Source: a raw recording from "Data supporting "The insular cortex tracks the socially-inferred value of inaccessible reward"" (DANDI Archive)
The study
Male mice learned that a cue predicts a chocolate milkshake. On separate days they got the cue with the reward out of reach while three, one or no other mice could get it; a free-access condition also existed. A test with innocuous and painful stimuli followed. The study asks how the insula represents a reward only others can reach, and whether exclusion changes responses to pain.

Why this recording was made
It is one of many miniscope sessions collected to compare these conditions across mice and social ranks. Here three other mice can get the milkshake. The subject is awake wild-type C57BL/6J male Cage19-M1, top rank in its cage. Anterior insular cortex is imaged by one-photon miniscope through a GRIN lens; GCaMP7f brightens when neurons are active. Left: fluorescence. Right: dF/F of the same field against each pixel's 25th percentile in this clip, -4.5% (black) to +52.9% (white). The clip covers 59.7 s from 15.5 min into a 54 min session; 200 frames, about 0.3 s apart, each averaging 3 raw frames. Cue times and scale are unknown. The stored movie was motion-corrected and apparently spatially filtered: dF/F is relative, and dark halos may be artefacts. The clip was not chosen for its content.

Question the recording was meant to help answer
Does activity in anterior insular cortex change during a session in which only other mice can reach the reward, and if so, where in the field and when?

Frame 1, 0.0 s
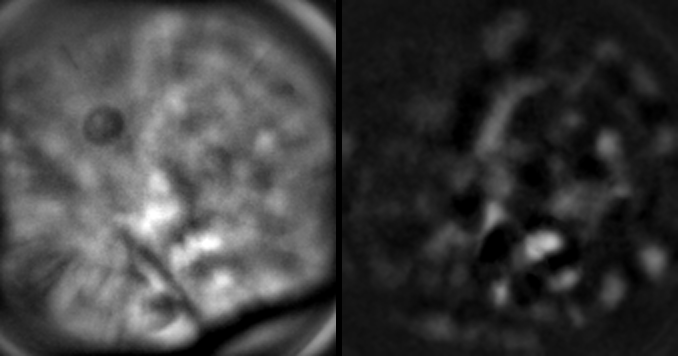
Anterior insular cortex is already active as the clip opens, but in a sparse, patchy way. This region combines taste, visceral and pain signals with motivational and social input, so it could plausibly represent a milkshake that three other mice can reach and this top-ranked male cannot. When its neurons fire, calcium enters through voltage-gated channels and binds GCaMP7f, which brightens; the signal then outlasts the spikes by a few hundred milliseconds or more, so it reports recent firing rather than single spikes.

The strongest dF/F comes from a compact, two-lobed source near the thin dark line, probably a blood vessel, that crosses the lower tissue. It could be two neighbouring neurons active together or one cell blurred by scattered light. Weaker spots nearby and toward the lens margin are probably other recently active cells, while the tissue on the far side of the vessel stays close to baseline. A faint elongated band may be neuropil or processes, or a vessel-related change in light. The dark surrounds cannot be read as inhibition, since filtering can create them.

The bright patches in raw fluorescence partly reflect indicator expression and out-of-focus tissue. With no cue times, this activity cannot yet be tied to reward or exclusion.

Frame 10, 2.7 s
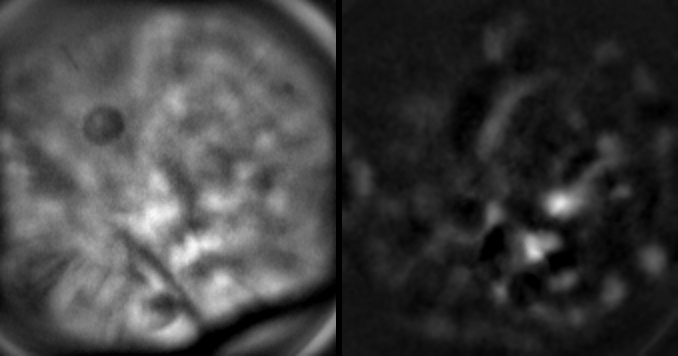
A second neuron, deeper into the field from the two-lobed source, is being recruited. Its dF/F starts as a diffuse glow and climbs steadily over about 2 s to become the brightest signal here, with raw fluorescence rising at the same place. GCaMP7f responds to a brief burst within a few hundred milliseconds, so this slow ramp probably reflects sustained or accelerating firing with calcium accumulating. As the soma brightens, a thin process lights up from it toward the lens margin, perhaps a dendrite filled by back-propagating spikes and its own calcium entry, though a neighbouring cell's neurite is possible.

The two-lobed source now looks more like two neurons: the lobe nearer the vessel brightens while its partner fades, which one blurred cell would not easily do. The elongated band and several peripheral spots weaken, so activity is shifting among cells rather than rising everywhere. Nothing here links this recruitment to the cue or reward.

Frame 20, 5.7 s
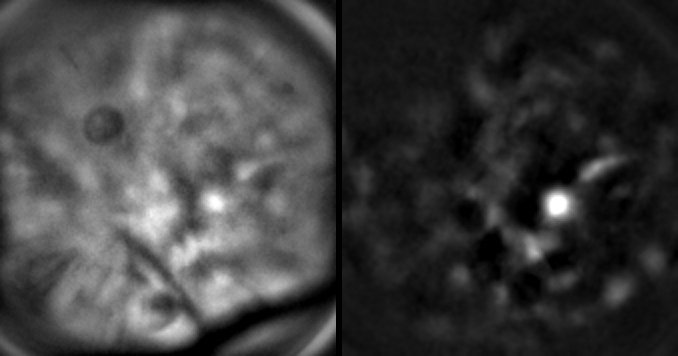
The recruited neuron keeps firing and now dominates the field. Its soma climbs without a dip, reaches the top of the dF/F scale by about 4.8 s, and stands out as a compact round spot in raw fluorescence too. GCaMP7f would decay noticeably within a second or so of spiking stopping, so a rise lasting several seconds probably means continued firing rather than lingering signal from one burst.

The process toward the lens margin brightens in parallel into a sharp, curved segment, as a dendrite of this cell would if spikes or synaptic input kept opening its calcium channels. A dark gap now separates it from the soma, however; filtering may create that gap, but an independent neurite remains possible, so the link is less certain than I implied.

Meanwhile both lobes near the vessel dim and the elongated band breaks up, so activity is narrowing onto few sources. A small focus shift could contribute, though most raw structure stays unchanged.

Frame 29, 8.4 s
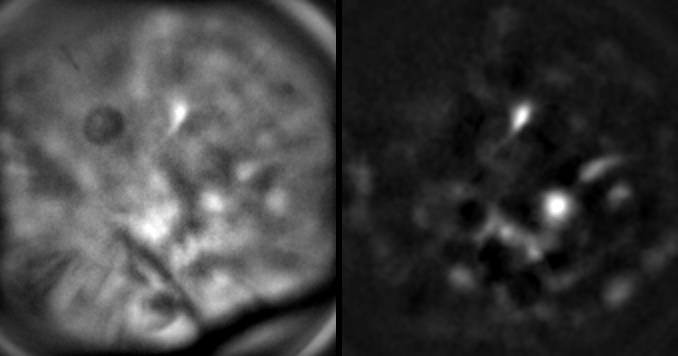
Three more cells join the active set. A neuron on the far side of the dominant cell from the vessel is barely detectable at 6.0 s, then climbs to near the top of the dF/F scale by 8.4 s, with raw fluorescence rising too. Such a ramp again suggests repeated spiking loading GCaMP7f with calcium rather than one brief burst. Its teardrop body tapers into a thin tail, probably a proximal dendrite of a pyramidal cell lying obliquely in the focal plane.

A second source, beside the vessel and just along from the opening pair, climbs more slowly, from about 10% at 6.0 s to nearly 30% by 8.4 s. With the fading vessel-side lobe it forms a short bright bar, but the lobe dims while it rises, so it is probably a separate neuron. A fainter source beside the curved segment appears more abruptly, between 6.6 and 7.2 s.

The dominant neuron stays near the top of the scale but dims in raw fluorescence, so its firing has probably slowed. The curved segment weakens slightly as well, which fits a shared cell without proving it. The staggered onsets argue against a field-wide brightness artefact; their behavioural trigger remains unknown.

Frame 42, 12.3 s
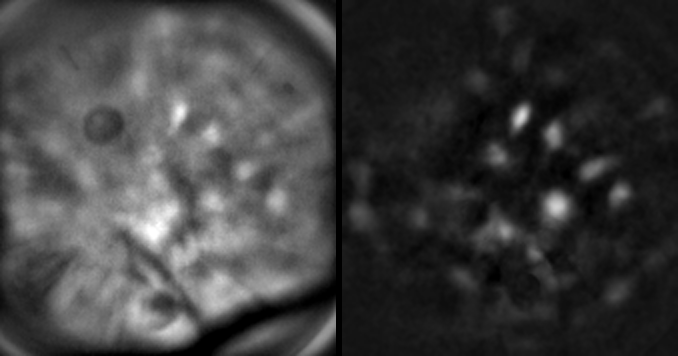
Activity is passing from the early cells to new ones. The dominant neuron has been dimming since about 6.6 s, hidden at first by the top of the dF/F scale, and by 12.3 s has lost roughly 40% of its peak signal. The teardrop neuron peaks near 9.6 s and begins to dim from about 10.5 s, and the vessel-side source that rose with it also peaks near 9.6 s, at about 35%, then falls. GCaMP7f would probably fall faster if spiking simply stopped, so their firing is more likely tapering. The teardrop's tail is lost by 10.2 s, before its soma clearly dims; thin dendrites extrude calcium quickly because of their high surface-to-volume ratio, though weak signal there also drops below detection sooner.

Two further neurons flank the teardrop cell, becoming distinct by 11.1 s and climbing together to 12.3 s; one condenses out of an earlier diffuse glow. Their near-simultaneous rise could reflect shared input, but one coincidence cannot show it. The cell beside the curved segment also strengthens.

That segment shortens into a compact oval and stays bright to about 10.2 s while the dominant neuron fades, so it is probably a separate neuron's soma, not that cell's dendrite as I proposed.

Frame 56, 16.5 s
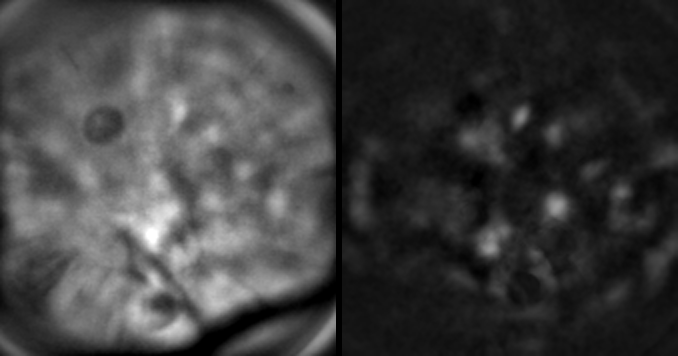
The whole active group of the past several seconds is winding down together. The dominant neuron, teardrop cell, both flanking cells, the oval soma and its neighbour, and the vessel-side source all lose dF/F gradually through about 15 s, without new peaks. Such a slow, roughly parallel decline probably reflects firing that tapers, perhaps as shared input wanes, since GCaMP7f would fall faster if spiking simply stopped. The dominant cell and the teardrop remain clearly above baseline.

Meanwhile another neuron beside the vessel is recruited. It is at baseline until about 11 s, climbs to about 25% by 16.2 s and overtakes the waning vessel-side source next to it, with a raw bright spot sharpening there. It lies about two cell widths from the opening pair, so it is probably a new member of the active set rather than one of those lobes firing again. Its rise while its neighbour falls also argues that the two are separate cells.

A broad patch emerges by 15.9 s beside the flanking cell farther from the oval soma, perhaps neuropil or deeper, out-of-focus cells. Irregular patches appear near the lens margin at the same time, and I would not yet count any of these as recruited neurons.

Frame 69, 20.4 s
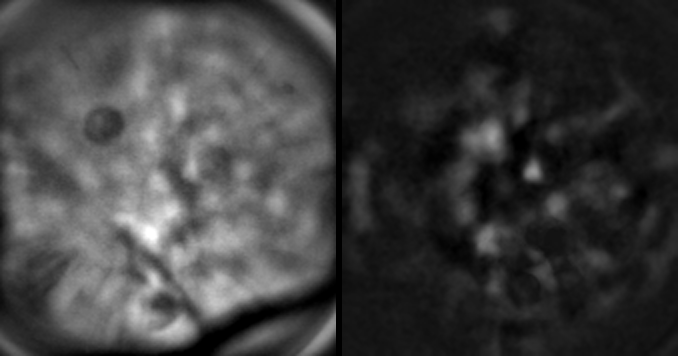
Activity is being handed to another neuron while the earlier group keeps winding down. A cell between the dominant neuron and the broad patch is faint at 17.7 s, then climbs through 20.4 s to become one of the brightest sources, and raw fluorescence rises at the same spot. A ramp of nearly 3 s again suggests repeated spiking loading GCaMP7f. Its small triangular outline would suit a pyramidal soma, though filtering could shape it. Meanwhile the dominant neuron and the teardrop group fade further.

The broad patch, which I declined to count as recruited neurons, now looks more like real activity: it persists, strengthens and separates into two lobes, with the inner one overtaking the outer. That suggests at least two blurred cells. Diffuse signal also spreads from it toward the vessel-side sources, perhaps as neuropil activity. The tissue stays in register to within a few percent of a cell's width, so sideways movement cannot explain these signals; light from cells above or below the focal plane still could.

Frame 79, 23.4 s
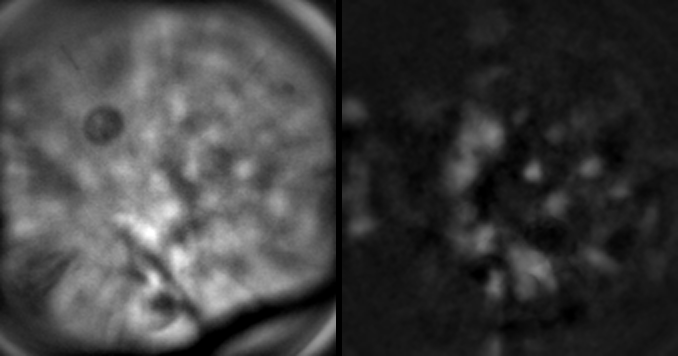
Firing is spreading to several small groups of cells rather than passing to one successor. An elongated source toward the lens margin climbs first, peaks around 21.6 s and then fades. Beyond the dominant neuron, a compact cell emerges from diffuse glow between 21.3 and 21.9 s, peaks near 22.5 s and brightens in raw fluorescence too. Its quick onset suggests a short burst loading GCaMP7f, unlike the earlier slow ramps. It lies almost exactly where the oval soma was active, so it is probably that neuron firing a second bout after several seconds near baseline. The triangular neuron holds its signal, then dims slowly, so its firing is probably tapering.

From about 22.5 s, a narrow wedge beside the vessel swells into a broad, uneven patch of about 20% dF/F, perhaps several blurred cells and neuropil. A dark area deepens next to it, over the site of the opening pair, so those cells are probably silent, with filtering beside a bright neighbour adding to the darkness. The vessel itself barely moves, too little to produce a rise of this size. The staggered peaks argue against a single synchronous population response, and their behavioural trigger remains unknown.

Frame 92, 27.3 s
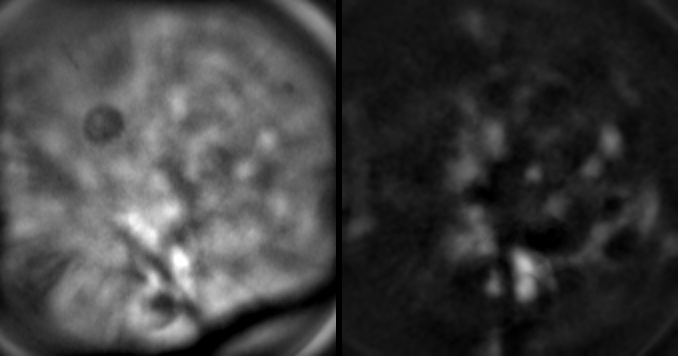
Activity is concentrating in a source beside the vessel while another neuron joins nearer the lens margin. The broad wedge I described resolves into two lobes that brighten to about 26 s, to roughly 40% and 30% dF/F, and then begin to sag slightly, with raw fluorescence sharpening into an elongated spot there, while its outer fan fades. This probably means one or two neurons are firing persistently, now standing out from blurred neuropil. The lobes lie along the vessel, but its edge holds position to a few percent of a cell's width, which could change brightness there by only a few percent, so real calcium is much the likelier cause.

The compact cell brightens again to about 24.6 s, then dims, so it fired in more than one bout. Just beyond it, a neighbour appears at about 26.1 s and climbs through 27.3 s as a discrete raw spot, a clearer case of recruitment. The triangular neuron and broad two-lobed patch weaken.

From 25.2 s a branching diffuse band links tissue toward the margin, plausibly neuropil. However, dark pockets deepen alongside it, so blood flow or filtering may contribute.

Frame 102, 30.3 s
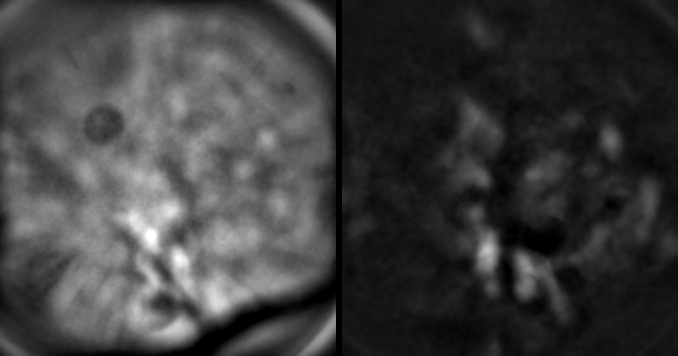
Activity next to the vessel is shifting from the two-lobed source to a cell across a narrow dark gap from it. Diffuse glow there condenses into an elongated source by 28.8 s and keeps climbing to 30.3 s, becoming the brightest here at about 35% dF/F, while a compact raw spot sharpens at its upper end. A ramp of about 2 s again suggests sustained firing, probably by one neuron emerging from blurred neuropil. It sits almost where the vessel-side neuron recruited at 11–16 s lay, so it may be that cell firing a second bout, though its outline is now longer.

The two lobes meanwhile dim gradually, as tapering firing would produce. From about 28.2 s a thin process beside them becomes clearer toward the lens margin. It could be a dendrite, but it strengthens while the lobes fade, so shared spiking explains it poorly. Both new signals run roughly along the vessel, yet the vessel holds its position, and a shift of its size could add only a few percent to the main source; the faint process, at about 10%, is less secure.

Farther away, the compact cell nearly returns to baseline, while its later-recruited neighbour dims more slowly; their separate time courses support two neurons. The branching band also weakens.

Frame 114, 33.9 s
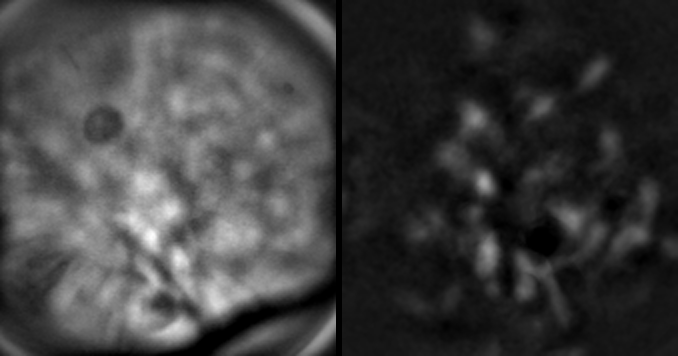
Activity is dispersing from the vessel into several small, separate sources deeper in the field. One compact neuron, just beyond the vessel-side elongated source, sharpens out of diffuse glow and climbs over about 3 s to become one of the brightest here, with raw fluorescence rising too, so it is probably firing repeatedly. Farther out, another cell condenses within a broad haze, strengthening until about 32.7 s and then holding.

Onsets elsewhere are staggered: an elongated source appears far from the vessel by 32.1 s and persists, while a cell between it and the condensed one jumps up only between 33.3 and 33.9 s, as a short burst loading GCaMP7f would. Separate timings again argue against one synchronous response.

The vessel-side source, its two-lobed neighbour and the later-recruited compact cell dim gradually. A patch also grows beside the deepening dark pocket near the vessel, from near baseline at 30.6 s to about 20% by 33.6 s. The tissue there shifts far too little to produce that, so the patch is probably another cell or blurred cells firing. The pocket covers the site of the opening pair, about 8–9% below baseline; those neurons are probably silent, and filtering or blood flow may deepen it.

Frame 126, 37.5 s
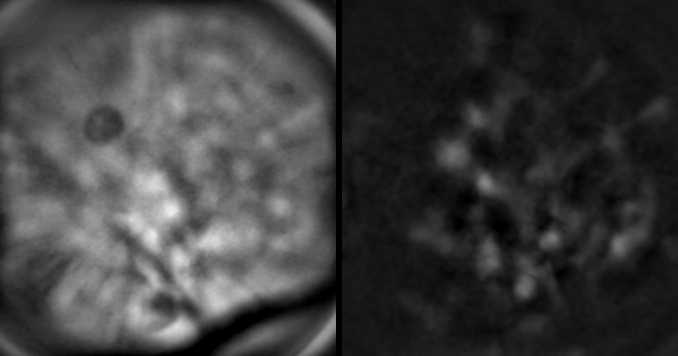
The cells recruited around 30–34 s are mostly falling quiet, while a few others take over. The cell that jumped up last, between the condensed cell and the far elongated source, is nearly gone by about 35.7 s, which supports my short-burst reading. The compact neuron beyond the vessel dims more slowly, as tapering firing would produce.

A source in the group nearer the lens margin contracts from a diffuse band into a compact spot between about 35.7 and 36.9 s, then holds, so one neuron there probably fired a fresh bout. The haze next to the condensed cell also strengthens into a rounded source while that cell fades, suggesting a second neuron.

Inside the dark pocket near the vessel, a small round source appears at about 35.4 s and climbs to about 20% by 37.5 s, filling the pocket. It lies within about a quarter of a cell width of the deeper lobe of the opening pair, so it is probably that neuron firing again after nearly half a minute near or below baseline. The adjoining patch weakens over the same time, as a neighbour falling quiet would, and the tissue stays in register, so movement is not needed to explain the exchange.

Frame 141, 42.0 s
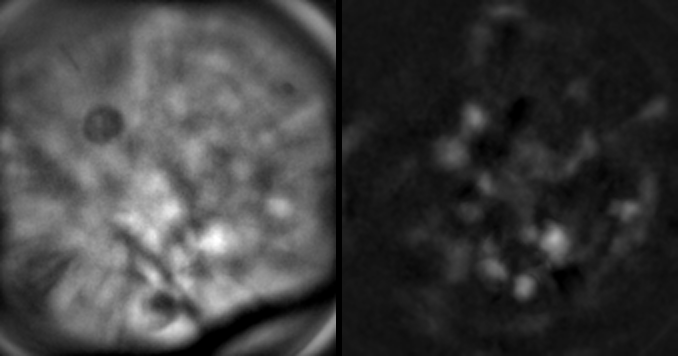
Sustained firing now concentrates in one neuron near the vessel, the round source that filled the dark pocket and probably the deeper member of the opening pair. Its dF/F climbs from 37.5 s to become the strongest here by about 39.6 s and stays high, while a raw spot brightens clearly at the same place. A rise above 30% far exceeds what shifting tissue could give. Its signal then widens on one side, so a second cell may be joining, although filtering could shape the dark area alongside.

Two other cells beside the vessel become active with it: one, at the outer lobe of the earlier two-lobed source, reaches about 24% by 39 s, dips and rises again, and another starts to climb from about 40.5 s. In the distant pair, the cell that had been weaker rises to about 39.6 s and then sags slightly while its rounded partner dims, so the two fire with separate time courses. Nearer the lens margin, the compact spot fades by about 40.5 s as a neighbour strengthens with raw support, again suggesting turnover among cells.

A thin, curved segment emerges around 40.5 s, possibly a dendrite, but no soma is clearly joined to it. The neuron beyond the vessel keeps dimming.

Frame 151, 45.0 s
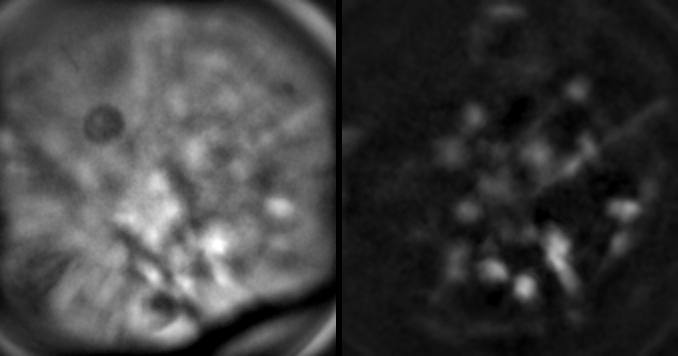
Activity spreads from the strong neuron near the vessel to several cells around it. That neuron has begun to taper, from about 34% dF/F at 40.2 s to 22% by 45.0 s, while an elongated signal grows from its edge, away from the field centre, from about 42.6 s and reaches 30% by 45.0 s, with raw fluorescence rising too. It could be a dendrite, but back-propagating spikes would fill one within milliseconds, and this signal starts about six seconds after the soma and climbs as the soma fades, so a second cell is more likely. It also replaces the dark area I noted there.

The two other vessel-side cells strengthen as well, one of them to about 33%. Beside the curved segment, a neuron condenses out of haze by about 44.1 s and holds; farther away, another sharpens mainly between 44.1 and 45.0 s. The distant pair keeps dimming, so turnover continues.

The curved segment peaks near 43.5 s, then fades into a long, straight line reaching the lens margin. A similar line exists in raw fluorescence, it brightens by only about 5%, and darkness deepens along one side, so a vessel or tissue border is at least as likely as a dendrite.

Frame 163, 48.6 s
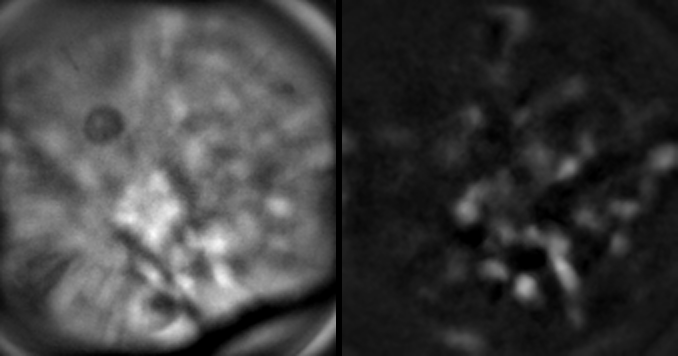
Beside the vessel, firing has shifted from the strong neuron to the elongated source on its edge. The neuron keeps dimming, as it has since about 41 s, in raw fluorescence as well, to about 16% by 48 s, while the elongated part peaks near 46.5 s at about 36% and stays the brighter of the two. A dendrite would not usually outlast its soma like this, so a second cell is more likely. A dark pocket deepens beside them, near the silent vessel-side lobe of the opening pair; filtering next to bright cells probably deepens it, and blood flow may add.

Where the curved segment lay, a compact source sharpens between 46.8 and 48.0 s, probably one neuron's fresh bout. The long line toward the margin vanishes by about 46.8 s and a dark band then forms along its course, which favours a vessel or tissue border over a dendrite. A source emerging near that line's outer end from 47.4 s is therefore uncertain, as is a hook-shaped signal at a distant margin.

On the opposite side of the field, a cell strengthens gradually, though with a new dark spot beside it, while several peripheral cells fade. Turnover continues without a shared onset.

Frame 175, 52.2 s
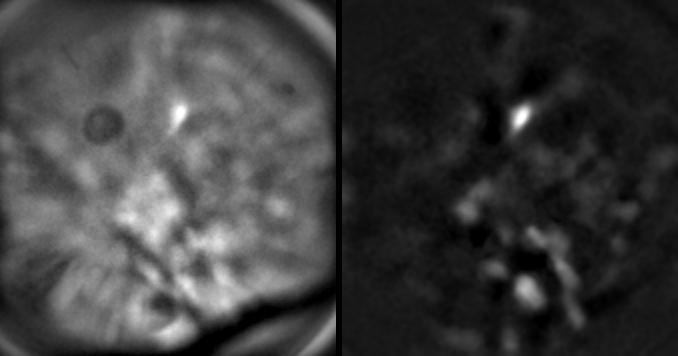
The teardrop neuron, on the far side of the field from the vessel, fires again and becomes the strongest signal here. It had been silent for about 25 s: it is barely above background at 48.6 s, climbs fastest between 49.2 and 50.4 s, nears the top of the dF/F scale by about 51 s and holds. Its position and compact, tapered outline match those of the cell active at 8–12 s almost exactly, and it reaches a similar peak, so this is the clearest case in the clip of one neuron firing two separate bouts. A rise over about 2 s followed by a plateau suggests repeated spiking that keeps GCaMP7f loaded, and the taper may be a proximal dendrite. Dark flanks deepen as it brightens, as spatial filtering would produce, so they are not evidence of inhibited neighbours.

Near the vessel, the elongated source fades, while a compact source across the dark pocket, at the outer lobe of the earlier two-lobed source, strengthens to about 41% by 50.4 s and then begins to dim. The fresh-bout cell and the source near the lens margin both decline, as does the dark band between them. The trigger remains unknown.

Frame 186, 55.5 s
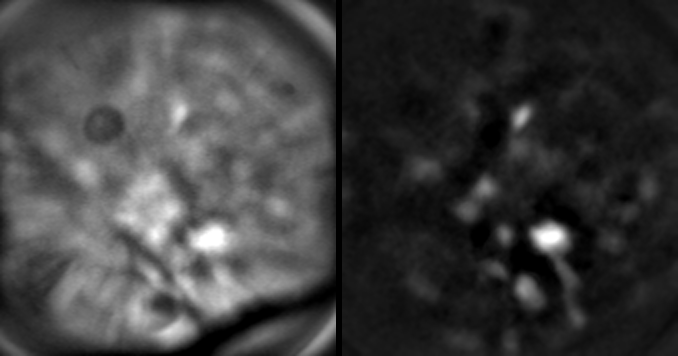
Firing is passing from the teardrop neuron to a source beside the dark pocket near the vessel. That source starts as an irregular arc of glow, climbs from about 52.2 s and reaches the top of the dF/F scale by about 55 s, with strong raw brightening in the same place. Such a ramp again suggests repeated spiking loading GCaMP7f. It lies where the strong neuron of 37–46 s fired, and close to the deeper lobe of the opening pair, so it is probably the same neuron in a third, stronger bout. Two lobes are visible on the way up before they merge, so a second, adjacent neuron may contribute. The strip running from it toward the lens margin does not brighten with it, so it is probably not a dendrite sharing those spikes. The deepening dark surround may come from filtering.

The teardrop neuron dims gradually from about 53.4 s, probably as its firing tapers. A faint straight line beyond it appears and fades within about 2 s; a neurite or a vessel edge could explain it.

Elsewhere, one member of a neighbouring pair strengthens while its partner holds, and a small source between this pair and the strong one emerges, where a vessel-side neuron had peaked near 10 s, so recruitment remains local.

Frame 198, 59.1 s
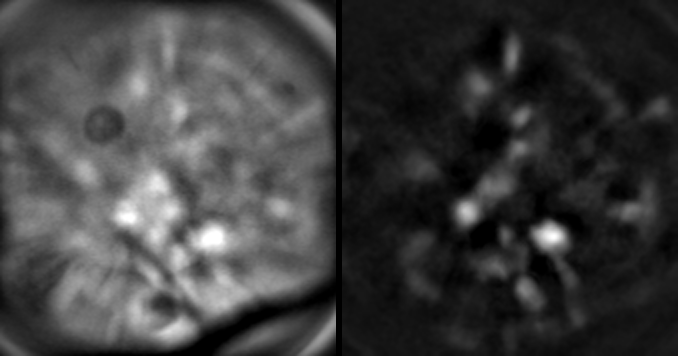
Firing is spreading from the strong neuron beside the dark pocket to the neighbouring pair. The strong source stays near the top of the dF/F scale until about 57 s, then dims slowly, as tapering firing would produce. In the pair, the member that had been weaker climbs from about 56.7 s through 59.1 s, with a raw spot sharpening there, while its partner broadens into diffuse glow. Their reversed ranking supports two separate neurons, with the climbing one probably spiking repeatedly.

Between this pair and the fading teardrop neuron, a small source condenses from about 57.9 s, possibly another recruited cell. A round glow and a narrow strip also emerge beyond the teardrop neuron, the strip from near baseline at 56.4 s to over 20% by 59.1 s along an existing raw streak. The tissue moves by only a few percent of a cell's width, too little to produce that, so a neurite or an elongated, partly out-of-focus cell is likelier. The fainter lines toward the margins remain uncertain.

Across the clip, small groups of cells have taken turns, and some have fired more than once. A field-wide rise or fall could not be seen here, because the stored movie keeps its mean brightness almost constant, and without cue times none of this activity can be tied to exclusion.

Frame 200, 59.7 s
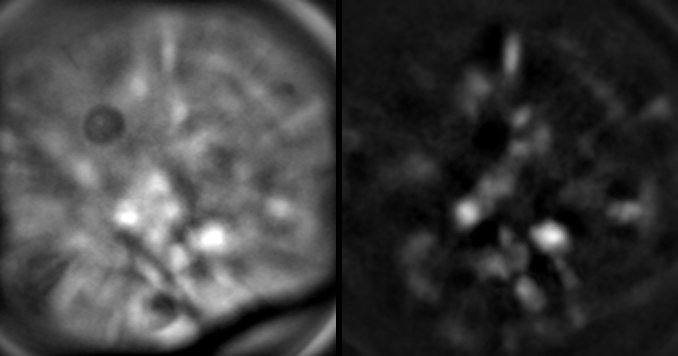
Activity in this patch of insula barely changes over the last 0.6 s, a short interval compared with the multi-second ramps seen earlier. The strong neuron near the vessel stays bright, and the climbing member of the neighbouring pair roughly holds its level, so neither shows clear further recruitment. Both are probably still spiking or only slowly tapering, since GCaMP7f stays bright for some time after firing.

The small source between the pair and the teardrop neuron weakens slightly while a faint glow strengthens beside it. This may be another cell joining, but two or three frames cannot separate that from blurred neuropil. The strip leading from the strong neuron toward the lens margin fades while that soma holds, mildly supporting a separate origin. The narrow strip beyond the teardrop neuron keeps brightening along an existing raw streak while the tissue stays in register, so a neurite or elongated cell is likelier than movement.

The clip therefore ends with activity still local and uneven, and its relation to the unreachable reward unresolved.

